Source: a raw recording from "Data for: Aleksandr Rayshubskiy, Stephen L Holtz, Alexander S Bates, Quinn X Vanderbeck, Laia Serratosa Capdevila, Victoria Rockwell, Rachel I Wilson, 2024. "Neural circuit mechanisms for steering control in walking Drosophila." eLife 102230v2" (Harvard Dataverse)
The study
Concerns neural circuits for steering in walking Drosophila. This imaging set has 177 trials of 60.5 s from four experimental and four control flies. It was apparently collected to record E-PG compass neurons while pump puffs (presumably ATP) were meant to activate P-EN1 neurons through the ATP-gated channel P2X2.

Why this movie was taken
It is one control trial, with P2X2 but no P-EN1 driver; genotype and indicator (GCaMP6f in E-PG neurons, 60D05) are inferred from labels. Two-photon imaging of the central complex in a living fly, inferred to be tethered on a ball. Top: green is channel 1 (inferred GCaMP6f), magenta the red detector (source unknown). Bottom: green dF/F of the same field, black-red-yellow-white for 0 to 1.4, against each pixel's 20th percentile. 250 frames, 0.242 s each. Inferred puffs at 6.6, 12.8, 19.1, 25.1, 31.0, 36.8, 43.0, 49.2 and 56.1 s; substance, dose and site unrecorded. Each frame averages 3 volumes of 16 planes, so depths overlap; smoothed, no motion correction, so brain movement can change dF/F. In dim recordings scattered mottling is mostly noise. Neuropil, orientation and scale are not given; walking is not shown.

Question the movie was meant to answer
Without the P-EN1 driver, does the green signal change over the trial, where, and is any change related to the puff times?

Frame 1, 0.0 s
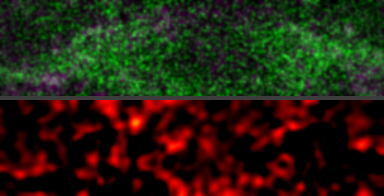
E-PG neurons are the compass cells of the fly's central complex. In other work, each has dendrites in one wedge of the ring-shaped ellipsoid body and sends outputs to one glomerulus of the protocerebral bridge and to the gall, at the side of the ring; a single bump of activity circles the ring as the fly turns (PMC5440168). P-EN1 neurons carry turning signals from the bridge back to the ring, offset by one wedge, and so push the bump around. ATP opens P2X2, so puffs should drive P-EN1 only where a driver expresses it; fly taste neurons carrying the gene without a driver ignore ATP (PMC7237442). This fly has no P-EN1 driver, so puff-locked responses would point to leaky expression, mechanical disturbance or ATP's own effects, while unlocked changes could be the compass following the fly's own turns.

The E-PG population is now in its pre-puff state, 6.6 s before the first inferred pulse. Resting GCaMP fills two broad lobes around a dark centre, with bright fibres leaving at each side. This is most likely the ellipsoid body, two sides of its ring with the lower part cropped, because the same view in other flies of this set opens into a ring. One bump, not a matched pair, should therefore be expected. None stands out: modest dF/F is scattered inside and outside the lobes, and its strongest small spot could be noise.

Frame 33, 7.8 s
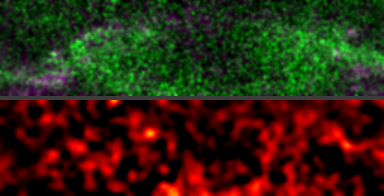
The E-PG population shows no lasting response to the first inferred puff at 6.6 s. At 6.8 s a brief patch ran along the rim of one lobe, with a second at the cropped border near the midline. Both had broken up by 7.3 s, and the midline patch was already rising by about 6.5 s, so the puff may not have caused it. The brain also shifted slightly at that moment, by about 1% of the field's height. At 7.8 s both lobes keep their resting GCaMP pattern and dF/F is again scattered, apart from weak stretches along the outer edge of the other lobe and the cropped border.

None is stronger than a patch that covered the upper part of that other lobe at 3.9 to 5.1 s, before any puff, and had gone by 6.6 s. A one-sided patch is what a weak bump would look like in the ellipsoid body, but signal this small is hard to tell from noise.

This is what a fly without the driver should show if the puff reached the brain and P2X2 is not leaking. A single puff is weak evidence, and a brief or small response could be missed.

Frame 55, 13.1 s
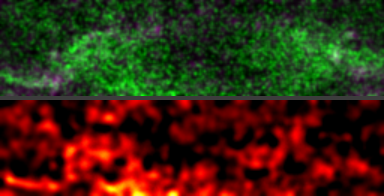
E-PG cells on one side of the ring have become active, opposite the side with the earlier patches, and this is the most coherent signal so far. Between 7.8 and 9.5 s only a weak patch, near the noise, drifted along the cropped border toward this side, so the first puff still has no clear delayed response. By 11.9 s, 0.9 s before the second puff at 12.8 s, dF/F already covered this lobe's rim and upper part. At 13.1 s, about 0.3 s after the puff, it is higher across the lobe and strongest along its lower border, where GCaMP is nearly half above rest.

The early start suggests spontaneous compass activity, with the puff possibly adding to it. A single active sector is what a bump in the ellipsoid body should look like. The thin strand beside the lobe brightens too; it lies where E-PG fibres run toward the gall, so active cells could light it. The brain did shift, by about 3% of the field's height between 12.1 and 13.1 s, but the border rise remains once that shift is allowed for. Leaky P2X2 is not needed to explain activity that began before the puff.

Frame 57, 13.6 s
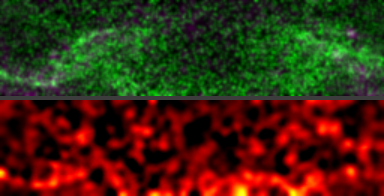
The E-PG activity has not stayed in one lobe but has moved around the ring. By 13.4 s dF/F in the lobe's body was weaker, and by 13.6 s, about 0.8 s after the second puff, only scattered patches remain there. The strongest signal now lies along the cropped border near the midline and reaches the lower edge of the other lobe, where it began building at 13.4 s. GCaMP in the midline sector is rising to more than half above rest just as the first lobe fades.

This hand-over from one sector to the next is how a single compass bump should travel around the ellipsoid body, probably as the fly turns, although walking is not shown. The strand beside the first lobe stays bright in GCaMP while its red signal barely changes, so it is more likely a fibre of the cells now active than tissue shifted into view.

The brain did move at this time, but moving brighter tissue across the cropped edge does not account for the whole rise. The second puff gives no clear sign of leaky P2X2, since the bump was already present; the puff, or a movement around it, could still have set the bump going.

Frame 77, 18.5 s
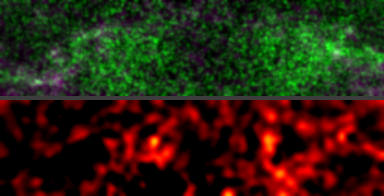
The E-PG population has returned to weak, scattered signal, so the bump around the second puff was transient. Activity near the midline at the cropped border was still strong at 14.3 s, 1.5 s after the puff, and gone by 15.3 s. The strand beside the first lobe peaked as it faded, at 14.5 to 14.8 s, with little red change, as fibres of the active cells might. The opposite lobe was then about a tenth above rest until 16 s, so a weakening bump may have continued around the ring.

The brain also shifted back over the same two seconds, which can explain the recovery of the bright spot in that opposite lobe. Movement and calcium both changed here, probably because both accompanied a bout of behaviour.

At 18.5 s, 0.6 s before the third puff, modest patches stand on the inner side of both lobes together. In the ellipsoid body a single bump would not be expected on both sides at once, and the patches are little stronger than the mottling, so they are more likely noise than compass activity. They cannot be a response to the coming puff.

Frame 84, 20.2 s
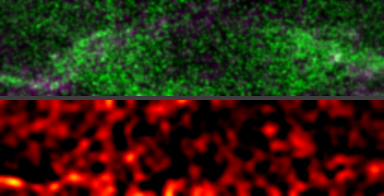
The E-PG population in the lobes shows no clear response to the third puff at 19.1 s, but the sector near the midline has begun to rise. The paired patches from 18.5 s had faded by 19.0 s, as noise would. At 19.4 s dF/F is slightly higher almost everywhere, inside and outside the lobes, and this fades by 19.7 s.

From 19.9 s, GCaMP rises along the cropped border around the midline, reaching about a third above rest by 20.2 s, and the strand beside one lobe brightens with it. The same pairing followed the second puff, and it fits E-PG cells of that sector becoming active together with their fibres, since the strand's red signal stays flat.

The brain also shifted by about 3% of the field's height between 19.4 and 20.3 s. The shift and the rise both began within about a second of the puff, so a startle or a movement set off by it is possible. Direct P2X2 activation would be expected to recur after every puff, and the first left only a flicker.

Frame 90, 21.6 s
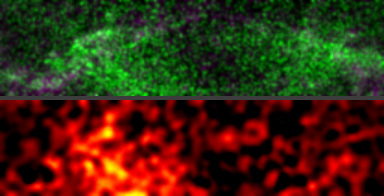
The E-PG bump has moved from the midline into the lobe that was active around the second puff, giving the broadest rise so far. GCaMP first strengthened at the cropped border (20.4 to 20.9 s), formed a strong band there by 21.1 s, about 2 s after the third puff, then filled the lobe's body by 21.4 s, where it averages a third above rest. At 21.6 s the rise persists, slightly weaker at the border and reaching the upper edge, while the other lobe stays near its scattered level.

The strand beside the lobe faded as the lobe rose and the midline sector weakened, as expected if the strand carries fibres of the midline cells. One sector taking over from its neighbour within about a second fits a bump pushed around the ring, probably during a turn, while the quiet opposite side fits the broad inhibition thought to keep the bump single.

The brain had been shifting since about 19.8 s and was settling back, so movement sharpens some edges but did not track the lobe's rise. Around the second puff the bump went the other way, from lobe to midline, and began before the puff; that argues against a stereotyped response from leaky P2X2.

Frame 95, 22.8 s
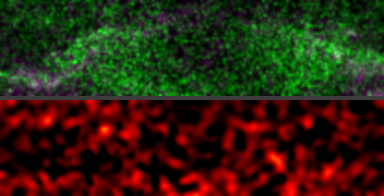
The E-PG bump has faded where it stood, and both lobes are back to weak, scattered signal 2.3 s before the fourth puff. The lobe dimmed over about a second: dF/F was still broad at 21.9 and 22.1 s, broke into patches at 22.4 s, lingered mainly along the cropped border at 22.6 s, and was gone by 22.8 s. In hippocampal neurons GCaMP6f falls by half in roughly 0.3 s (PMC5138832), so this slower decline probably reflects firing that tapered off.

No bump took over elsewhere within view. Bright spots low in the other lobe at 22.1 and 22.6 s were small and unsustained. The bump may have weakened in place, or moved into the cropped part of the ring. In other flies of this set, a bump also comes and goes on one side of the ring.

The brain drifted gradually back during these seconds, too little and too slowly to erase the lobe's signal by itself. The timing after the third puff alone cannot establish a link.

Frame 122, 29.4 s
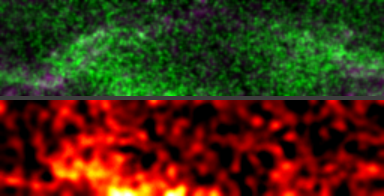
The E-PG bump has returned to the same side of the ring, long after one puff and well before the next. After the fourth puff at 25.1 s this lobe stayed near baseline for more than two seconds, with no response. Activity gathered first at the cropped border, reaching about 60% above rest near the midline at 29.0 to 29.2 s, when the strand and the lobe's rim were also bright. At 29.4 s it is spreading into the lobe, strongest along the border toward the midline, 4.3 s after one puff and 1.6 s before the next.

The path is the one taken at about 21 s, midline sector first, then the lobe, with the strand fading as the bump leaves the midline. GCaMP is visibly brighter in the lower lobe without a matching red increase, which favours calcium over movement. The brain did shift by about 2% of the field's height at 27.8 to 28.2 s, about a second before the lobe filled, perhaps because the fly started to move.

The other lobe stays quiet, as a single bump requires. Activity has now begun before one puff and at different delays after others, which argues against leaky P2X2 driving it.

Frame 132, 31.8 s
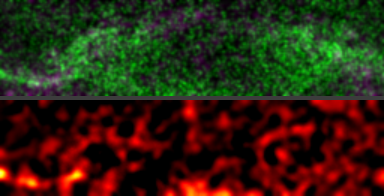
The E-PG bump crossed the lobe, peaked and slid back toward the midline, largely without help from the fifth puff at 31.0 s. At 29.9 s strong dF/F filled the lobe from its upper edge to the cropped border, over 40% above rest on average, while the midline sector it had come from fell below its usual level, as broad inhibition around a bump would produce. A streak lit above the lobe too, perhaps fibres or out-of-focus parts of the active cells. By 30.6 s the lobe had broken into an upper rim and a lower patch, and by 31.1 s it was clearly weaker. The lobe's activity lasted about 2 s, so E-PG firing was sustained and then tapered off or moved on.

By 31.8 s, 0.8 s after the puff, the lobe is near baseline, while the border near the midline and the strand have brightened together. The brain is almost still at this time, so movement does not explain the pair. The midline sector had begun recovering before the puff, which makes the bump's own return likelier than a puff-driven response. Leaky P2X2 is not needed, though a small effect of the puff on the bump's movement cannot be excluded.

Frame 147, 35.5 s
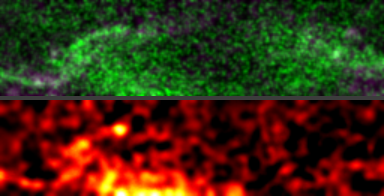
The E-PG bump is back on the same side of the ring, 1.3 s before the sixth puff. The lobe stayed near or below baseline from 32.6 to 34.3 s, with only weak activity near the midline and in the strand, so the fifth puff produced no sustained early response. By 35.0 s dF/F had climbed along the lobe's rim and the cropped border; by 35.5 s it is strongest in the lower lobe and along that border, where GCaMP itself is about three quarters above rest.

This time the bump sits lower on the ring, spanning the border from the lobe to the midline, and only about a quarter above rest in the lobe's body. That would explain why the rim and the strand are bright together: the rim has followed the border below the lobe, and the strand the sector near the midline. The brain moves little over this interval, which strengthens the reading as calcium.

The other lobe remains scattered. This rise and the one at 29.4 s both appeared roughly 3 to 4 s after a puff. With puffs about 6 s apart, spontaneous activity could easily do that, though a delayed effect cannot be excluded. The different timing after the third puff argues against a fixed, leaky-P2X2 response.

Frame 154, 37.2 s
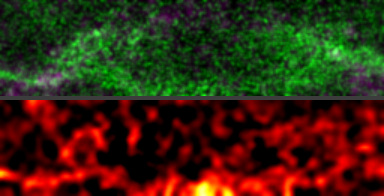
The E-PG bump left the lobe before the sixth puff at 36.8 s and moved toward the midline, so that pulse neither started nor stopped it. dF/F stayed strong in the lower lobe and cropped border through 36.0 s, fell by 36.4 s, and left mostly patches there by 36.7 s. As the lobe dimmed, the strongest border activity slid inward, reaching the midline sector at 36.7 to 37.2 s at about two thirds above rest. The total did not vanish; it changed place, which is how a compass bump should behave if the fly turned.

At 37.2 s, 0.4 s after the puff, the border near the midline is strongest and the strand stays bright with it. The slide began about half a second before the puff, so a nudge by the puff is not needed. Brain movement cannot account for it either: the brain shifted by only about 1% of the field's height between 36.4 and 37.4 s, and the strand's red signal hardly changed.

The lobe's upper rim sharpened into a thin arc as the lobe peaked, then blurred. It has dimmed with the border below the lobe, so it may be a fibre bundle of those cells. The other lobe shows only weak, diffuse signal.

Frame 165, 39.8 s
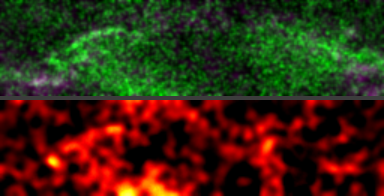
The E-PG bump has moved back from the midline into the lobe that keeps brightening. After the sixth puff it stayed near the midline through 37.7 s, weakened and slid toward the lobe over 38.1 to 39.4 s, and by 39.8 s is strong again below that lobe, about half above rest. It has thus gone from lobe to midline and back within about 4 s. Such a gradual, reversing drift fits a compass bump following the fly's slow turns better than a brief nudge from the puff. That only one place is active at a time fits the ellipsoid body, where a single bump is expected.

The strand, bright while the bump was near the midline at 38.1 s, fades as the bump leaves, and a spot at the lobe's outer edge lights up instead. Different fibres therefore brighten as different cells take over. The brain moved by about 1% of the field's height meanwhile, which may sharpen the upper rim but does not carry signal sideways along the ring. Modest patches recur on the inner side of the other lobe from 38.4 s and stay near the noise.

This rise comes 3.0 s after the puff, similar to those after the fourth and fifth, so a delayed effect is worth testing, although the continuous drift gives no clear onset to link to the puff.

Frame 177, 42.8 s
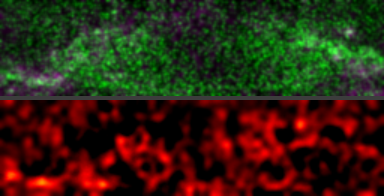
The E-PG bump below the lobe weakened quickly and reappeared only faintly. It was nearly gone by 40.3 s, within half a second of its peak, a fall compatible with GCaMP6f decay after firing stops. The brain also shifted by about 2% of the field's height between 39.8 and 40.8 s, so part of the change may be movement, although the border signal falls even when that is allowed for. In other work E-PG bump amplitude varies with turning speed (PMC5440168), so a weak bump may mean that the fly slowed, though walking is not shown.

The lobe's upper rim outlasted the border, tightening by 40.8 s into a thin arc over a largely quiet interior, then fading. Because the brain was shifting then, this arc is the part most likely to owe its shape to movement.

From 41.8 s weak activity returned at the cropped border and drifted toward the midline, and the strand beside the lobe brightened about 30% without a red change. At 42.8 s the strand is strongest. It has risen with the midline sector before, so E-PG fibres active at low level explain it better than brain drift. The seventh puff is still 0.2 s away, so this needs no puff. The other lobe stays scattered.

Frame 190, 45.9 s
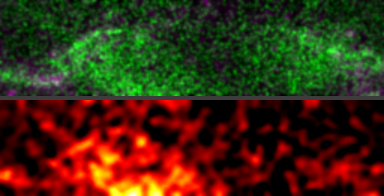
The E-PG bump is rising strongly again in the same lobe, 2.9 s after the seventh puff at 43.0 s. No broad response came sooner: both lobes stayed scattered through 44.2 s, with weak border activity around the midline. From about 45.0 s a stronger border patch slid outward from the midline, and between 45.4 and 45.9 s dF/F filled the lower lobe and cropped border and spread upward, a rise quick enough for GCaMP6f. The bump again entered the lobe from the midline side.

The brain shifted by about 3% of the field's height between 44.7 and 45.9 s, starting roughly half a second before the lobe lit up. That shift probably sharpened the upper rim into an arc while the interior was still weak. It does not create the lobe's rise, where GCaMP is brighter without a matching red increase. Brain movement came just before activity around 20 and 28 s too, so the fly may begin to move and then turn the bump. The other lobe is quiet.

Rises have followed five consecutive puffs, but their delays run from about 2 to nearly 5 s in gaps of only about 6 s. A slow sensory or behavioural reaction to the puff is possible; so is spontaneous turning. Directly gated P2X2 should act sooner.

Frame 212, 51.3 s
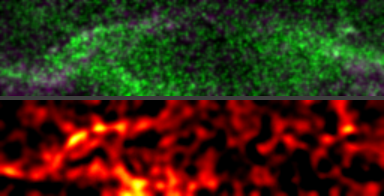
The E-PG cells of this lobe have just produced the trial's strongest bump, and it left before the eighth puff at 49.2 s. The rise that began by 45.9 s exceeded the dF/F scale across much of the lobe at 46.9 and 47.6 s, with GCaMP roughly doubled and little red change, then fell to weak patches by 48.6 s. The bump had slid outward from the midline as it grew. At its peak the midline sector dropped well below its usual level and the opposite lobe stayed quiet, so the active cells probably silenced the rest of the ring through broad inhibition. A spot above the lobe and another beside its outer edge lit up in step with it, and are probably processes or cell bodies of the same cells.

The bump then moved back: border activity reappeared toward the midline from 48.6 s, before the eighth puff, and the strand brightened with it to about half above rest by 50.3 s while its red signal barely changed. From 49.6 to 51.3 s the border below the lobe and the rim were active again. This is the bump returning rather than movement, since the brain was nearly still until 50.5 s. No prompt leaky-P2X2 response is needed. The big event peaked about 4 s after the seventh puff, so a delayed reaction remains possible.

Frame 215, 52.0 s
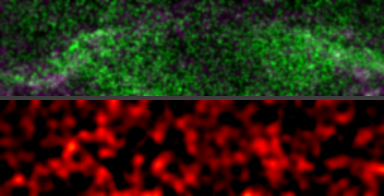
The E-PG population has returned to weak, scattered signal 2.8 s after the eighth puff, without another broad rise so far. The lobe's upper rim lost most of its dF/F between 51.3 and 51.5 s, apart from one spot at its outer edge. The cropped border stayed raised through 51.8 s, spreading a little toward the midline as it weakened, and was nearly gone by 52.0 s. The border decline fits GCaMP6f decaying after modest firing in cells mostly below the field.

The brain shifted twice here, by about 2% of the field's height at 50.5 to 51.0 s and back at 51.3 to 52.0 s. The rim's abrupt change falls on that return, so its timing probably owes something to movement, although rim and border have otherwise risen and fallen together, as parts of the same cells would.

At a similar delay after the seventh puff, this lobe was already filling strongly. The border activity after the eighth puff was a bump already on its way back before the pulse, so the two puffs do not give a matching sequence, though a rise nearer 4 s remains possible. The other lobe has only modest inner patches, no stronger than the mottling.

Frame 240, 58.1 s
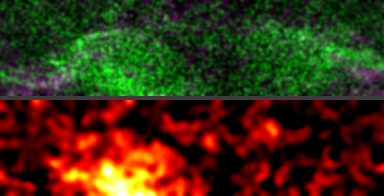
The E-PG bump has fired up again strongly on the same side of the ring, this time about 2 s after the ninth puff at 56.1 s. The lobe was still scattered at 57.1 s. A small rise passed through the midline sector at about 57.5 s, then by 58.1 s dF/F fills the lobe's lower body and nears the top of the scale at the cropped border, while the midline falls below its usual level. The midline-to-lobe path repeats the approach seen at 21, 29 and 46 s. GCaMP is brighter in the lobe without a matching red increase, which favours calcium, and the rise survives the small brain shift, about 1% of the field's height, that came just before it. The other lobe is quiet, as expected with a single bump.

A weaker rise at 53.0 s, 3.8 s after the eighth puff, had left the lobe's body by 53.9 s, with border patches remaining until 54.9 s. Rises have now followed seven successive puffs, at delays from about 2 to nearly 5 s. In gaps of about 6 s that spread is little better than chance would give. Directly gated P2X2 should act sooner, unless ATP arrives slowly; a sensory or behavioural reaction, ATP's own action or coincident spontaneous turning all remain possible.

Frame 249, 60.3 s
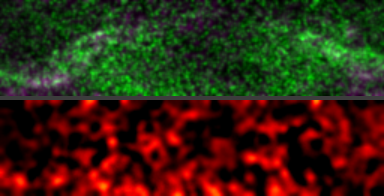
The E-PG cells of the active lobe fell quiet before the trial ended. dF/F stayed strong through 58.8 s, averaging about half above rest across the lobe, then fell to a broken rim and patches by 59.3 s, a drop quick enough for GCaMP6f decay after firing stops. As the lobe dimmed, border activity slid back toward the midline from about 59.0 s and lingered there, so the bump probably weakened and moved rather than simply switching off. By 60.3 s only weak patches remain along the border.

Without the P-EN1 driver, then, GCaMP does change, mainly as repeated one-sided rises lasting roughly 1 to 3 s that travel between this lobe and the midline, much as an intermittent compass bump would in the ellipsoid body. No strong prompt response follows every puff, which argues against direct P2X2 activation through leaky expression. In an experimental fly of this set, with P2X2 in P-EN1, E-PG activity rose strongly within about a second of all six puffs. A slower sensory, behavioural or ATP effect remains possible here, but delays vary from about 2 to nearly 5 s, the early puffs do not fit clearly, and spontaneous activity could coincide with pulses this regular.

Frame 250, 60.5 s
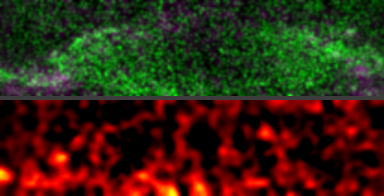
The E-PG cells of the active lobe stay quiet as the trial ends, 4.4 s after the ninth puff. dF/F in the lobe's body is as low as at 60.3 s or lower, and the other lobe has only scattered patches. The sector near the midline at the cropped border and the strand are brighter together, GCaMP there being about a third above rest. They have risen together throughout, so a weak bump probably sits near the midline, though one last frame cannot show whether another rise is starting.

The conclusion is unchanged: this fly shows recurrent one-sided calcium rises without the P-EN1 driver, but no strong prompt response that would point to leaky P2X2. Comparing rise times across trials, alongside walking, would test whether the delayed rises follow the puffs or the fly's own turns.

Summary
E-PG neurons are the fly's compass cells. In other work a single bump of their activity circles the ring-shaped ellipsoid body as the fly turns, and P-EN cells shift it (PMC5440168). The neuropil here is most likely that ring, with its lower part cropped: sibling recordings show the same two sides around a dark centre. Without a P-EN1 driver, puffs should not directly drive P-EN1.

E-PG signal was weak and scattered at first. A bump appeared in one lobe from 11.9 s, before the second puff, and passed the midline by 14 s. It returned to that lobe at about 21–22 s and 29–31 s, lay along its lower border at 35–36 s, slid to the midline by 37 s and came back by 39.8 s. The strongest event, about 46–48 s, roughly doubled GCaMP and exceeded the dF/F scale; a weaker one came at 53.0 s and a strong one at 58–59 s. Activity often entered the lobe from the midline and returned to it. At the strongest peaks the midline sector fell below its usual level while the opposite lobe stayed quiet, as broad inhibition around a single bump predicts. The strand beside the lobe rose with the midline sector without a red change, so it is probably a bundle of E-PG fibres. The brain did move, by up to about 3% of the field's height, but the main rises survive correction for that.

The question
Mostly answered. The green signal changes without the driver, in one side of the ring and along its cropped border toward the midline: compare 35.5 and 45.9 s with 0.0 s, and 46.9–47.6 s for the peak. No strong prompt response followed the puffs in the lobe, whereas in an experimental fly of this set E-PG activity peaked 0.4–0.9 s after all six puffs. This argues against fast, leaky P2X2 activation. The midline sector averaged about a tenth higher in the first second or so after puffs, mainly after the second and third; with several regions compared and the brain moving, that is only a hint.

Lobe rises followed the third to ninth puffs, peaking about 2 to nearly 5 s later. Signal 2–4 s after puffs was no higher than expected if the puff times were slid along the trial, so this trial gives no good evidence of a delayed link. A control fly with no logged puffs showed similar comings and goings of a bump.

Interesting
1. The bump favoured one side of the ring and moved between it and the midline, clearest from 35.5 to 39.8 s. Movement of the activity: fairly sure; that it follows turns: a guess, because walking is not shown. Image the whole ring and compare bump position with ball rotation.

2. Different fibres lit with different sectors: the strand with the midline, the spots above and beside the lobe with the lobe itself. They are probably E-PG processes, the strand perhaps running to the gall. Fairly sure they follow calcium; identity unsure. Trace them with sparse labelling.

3. Brain shifts tended to come about half a second before the activity, for instance near 20, 28 and 45 s. The fly may start to move and then turn the bump. Moderately sure of the timing; the behavioural cause is a guess. Record walking, correct motion in three dimensions, and compare ATP, saline and no-puff trials at randomised intervals.

